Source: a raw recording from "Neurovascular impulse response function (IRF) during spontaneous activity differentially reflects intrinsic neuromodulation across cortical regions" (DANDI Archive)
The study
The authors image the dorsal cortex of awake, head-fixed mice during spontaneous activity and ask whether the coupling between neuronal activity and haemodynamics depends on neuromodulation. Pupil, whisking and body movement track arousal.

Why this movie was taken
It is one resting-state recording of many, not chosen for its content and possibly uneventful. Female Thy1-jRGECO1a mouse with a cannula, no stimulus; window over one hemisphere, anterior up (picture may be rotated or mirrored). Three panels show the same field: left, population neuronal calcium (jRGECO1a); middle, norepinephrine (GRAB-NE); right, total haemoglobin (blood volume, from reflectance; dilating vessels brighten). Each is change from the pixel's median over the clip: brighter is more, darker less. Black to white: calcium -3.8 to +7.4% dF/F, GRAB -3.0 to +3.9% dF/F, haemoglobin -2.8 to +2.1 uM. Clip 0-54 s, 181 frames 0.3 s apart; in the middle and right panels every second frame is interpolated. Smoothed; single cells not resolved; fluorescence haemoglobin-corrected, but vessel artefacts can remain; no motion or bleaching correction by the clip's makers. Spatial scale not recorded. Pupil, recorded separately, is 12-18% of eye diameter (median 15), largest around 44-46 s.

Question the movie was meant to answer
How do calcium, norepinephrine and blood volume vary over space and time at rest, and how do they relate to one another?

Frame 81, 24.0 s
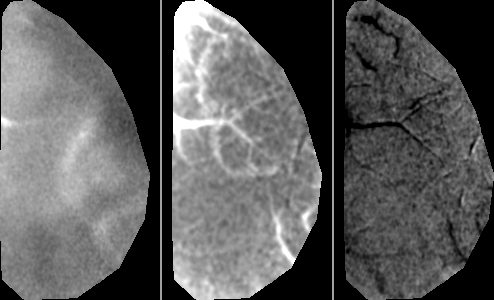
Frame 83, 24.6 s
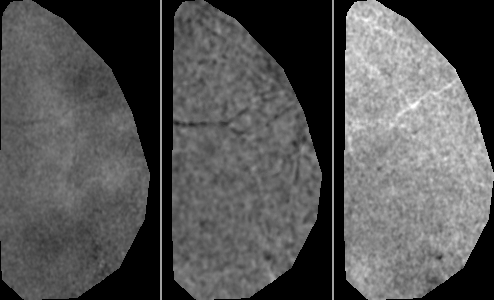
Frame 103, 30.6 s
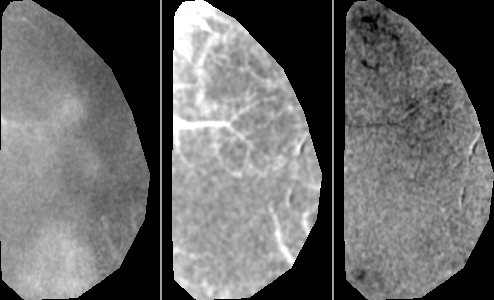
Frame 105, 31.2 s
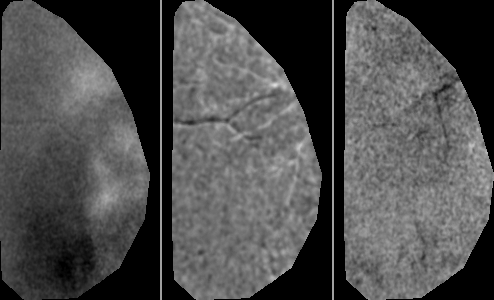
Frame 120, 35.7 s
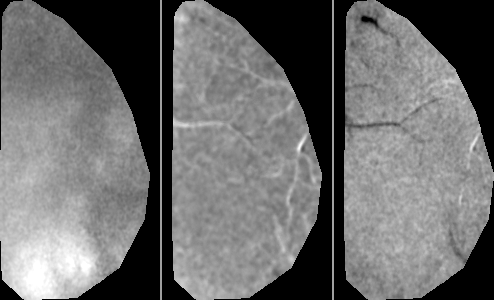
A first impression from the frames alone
Two kinds of rapid blood-volume loss that may belong to opposite cortical states. Seen: in one type (24.0, 30.6, 35.4, 43.2 s) the medial and/or anterior vessels darken in haemoglobin, the medial vessel brightens in GRAB-NE, and medial-posterior calcium is broadly raised. In the other type (26.1, 32.4, 38.4, 52.2 s) the loss lies more in tissue or in the lateral branches, the medial vessel is dark or not bright in GRAB-NE, the closed anterior outline brightens, and calcium is lower or patchy with silent zones. The notes discuss these losses one by one as artefact or venous emptying, but do not sort them or link each type to a neuronal state. Inference: the first type may be a micro-arousal, muscle contraction or deep breath that empties veins as cortex activates; the second may be arterial or tissue volume loss, or axial brain movement, in quiet cortex. At 42.9 s anterior vessels are already dark before the steep calcium jump at 43.8 s, so peak firing cannot have caused that loss. Caveats: only about four examples of each type, 26.1 s is an interpolated vascular frame, broad activity at 9.0 and 29.1 s lacks clear vein darkening, and less absorption could inflate calcium.

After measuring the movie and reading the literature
Vein blood dips coincide with medial calcium signal
In two of three recordings from one mouse, brief dips of blood in large surface veins tended to fall on frames with a raised medial-cortex calcium signal (7 of 11 dip frames clearly raised in this movie), but dips in tissue or arteries marked no quiet brain state, the cause is untested, and part of the calcium rise may be optical.

What could not be tested comes first: axial brain movement, breathing, full-rate reflectance and an inert red fluorophore. The cause is therefore unknown.

The reader proposed two kinds of sudden surface blood loss belonging to opposite cortical states. Two vessel patterns are there. Medial, anterior and posterior-lateral vessels, probably veins, lose haemoglobin together (rho 0.60-0.72), independently of a lateral tree that is probably arterial (rho 0.05). Vessel identity is inferred from shape.

The vein half holds in part. In 11 vein-loss frames (about nine episodes) mean medial-posterior calcium is +1.70%, with 7 of 11 above +1%, against +0.10% in ordinary frames. It survives removal of the 43 s event and of local haemoglobin. It is not one-to-one: about 7 of 12 calcium peaks above 2% lack a marked vein dip. It recurs in the same mouse's other rest clip, but is not established in two other mice or under blockade: 2 of 5 calcium movies, 1 of 3 mice. With automatic vessel masks the main-clip effect is not significant, and the medial vessel alone shows none.

The quiet half fails. The 18 tissue or lateral-branch frames have ordinary calcium (-0.11%); the reader's four rank at the 8th, 52nd, 75th and 30th percentiles; in the other clip tissue drops go with raised calcium. Whether the drops are discrete is unresolved: the vein-minus-tissue axis favours one cluster, some multi-feature fits favour two. The GRAB outline follows tissue haemoglobin (rho -0.77).

Artefact is a serious rival. In a mouse with a mutant sensor, vein loss brightens veins and tissue (+0.75%), as much as GRAB in this mouse (+0.71%). In the second clip the calcium rise is one frame wide, and in both clips calcium in neighbouring frames is not significantly related to veins.

Processing matters. Keeping every sixth 10 Hz frame aliases heartbeat and breath (rates) and makes one-sample dips; tissue haemoglobin is nearly uncorrelated at 0.6 s (0.10). Decimation alone would not align calcium with veins, but same-frame haemoglobin correction or movement could. Median subtraction, smoothing, clipping and a 54 s excerpt limit sizes and counts.

Best reading: a movement or breath that squeezes large veins while medial cortex activates, over unrelated arterial and pulsatile fluctuation. Fast draining-vein loss is known at locomotion onset (PMC11931294), without neural recording; what is new is a same-frame calcium association at rest in one animal. The decisive test is full-rate reflectance, accelerometer and breathing around vein dips in several mice, with an inert red fluorophore.

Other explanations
1. Same-frame optical artefact (axial movement or residual haemoglobin correction lifting calcium): about 33%. For: one-frame calcium in other6; medial vessel visible in calcium map; mutant green sensor, inert to NE, rises in tissue with vein loss (+0.75 vs -0.14), as much as GRAB in main (+0.71). Against: calcium link survives local HbT regression and has a medial pattern unlike HbT; the mutant test is green, not red.
2. Two discrete drops in opposite states (reader): about 4%. For: distinct maps, A-B difference, multi-feature mixtures preferring two components. Against: B equals ordinary frames; 2 of 4 reader B frames at or above the median; largest drop at the 75th percentile; other6 tissue drops have raised calcium; unimodal main axis.
3. NE vasoconstriction: about 5%. For: tissue GRAB high in A; link absent under blockade. Against: sub-second speed; same in the mutant sensor; blockade clip is a single near-still recording with smaller fast HbT change (0.25 vs 0.71 uM per 0.6 s) and only one vessel tested.
4. Firing causes vein loss: about 3%. Against: zero lag at 0.3 s resolution; at 43.2 s veins are lowest before the 43.8 s peak, though calcium is already +4.2%.
5. In-plane motion: about 4%. Shift similar in A and B; partial rho -0.27 (p 0.04) after shift, tissue HbT and trend. Lateral x-shift does correlate with vein index (rho -0.35), against my reading.

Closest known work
Nearest: PMC11931294 (opened, passages), Eyre 2025. Same: awake head-fixed mice, optical HbT, fast early loss in large draining and meningeal veins, with pressure or startle artefact discussed. Differs: at locomotion onset, no neural recording. Left as new: same-frame calcium association at rest, 2 clips of 1 mouse.
PMC4181491 (opened), Gao & Drew abstract: most dural vessels constrict in locomotion, pial vessels dilate; no calcium.
PMC6893036 (opened, passages), Zhang 2019: heart and breathing rates; no vein-calcium link in passages read.
PMC12119086 (opened, passages): inert GFP changes about 1% at locomotion onset, supporting the artefact rival; two-photon.
PMC11177117 (opened, passages): the lab's method; no such finding in passages read.

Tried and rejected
Two discrete classes: mixed mixture results, not established. Automatic vein masks (r 0.90 with manual): main effect not significant. Vein loss leading calcium: rejected as unsupported; main correlations are -0.43 at lag 0, -0.31 at +0.3 s and -0.20 at -0.3 s, but other6 reads -0.23 at -0.3 s and +0.09 at +0.3 s. In-plane shift and local HbT as sole cause: not supported. Whole-field tissue HbT vs calcium: none in main (rho -0.05 to -0.14), present in other6 (-0.43). Many cutoffs and vessel choices were tried, without multiplicity correction. Source paper and abdominal brain-motion searches found nothing usable.

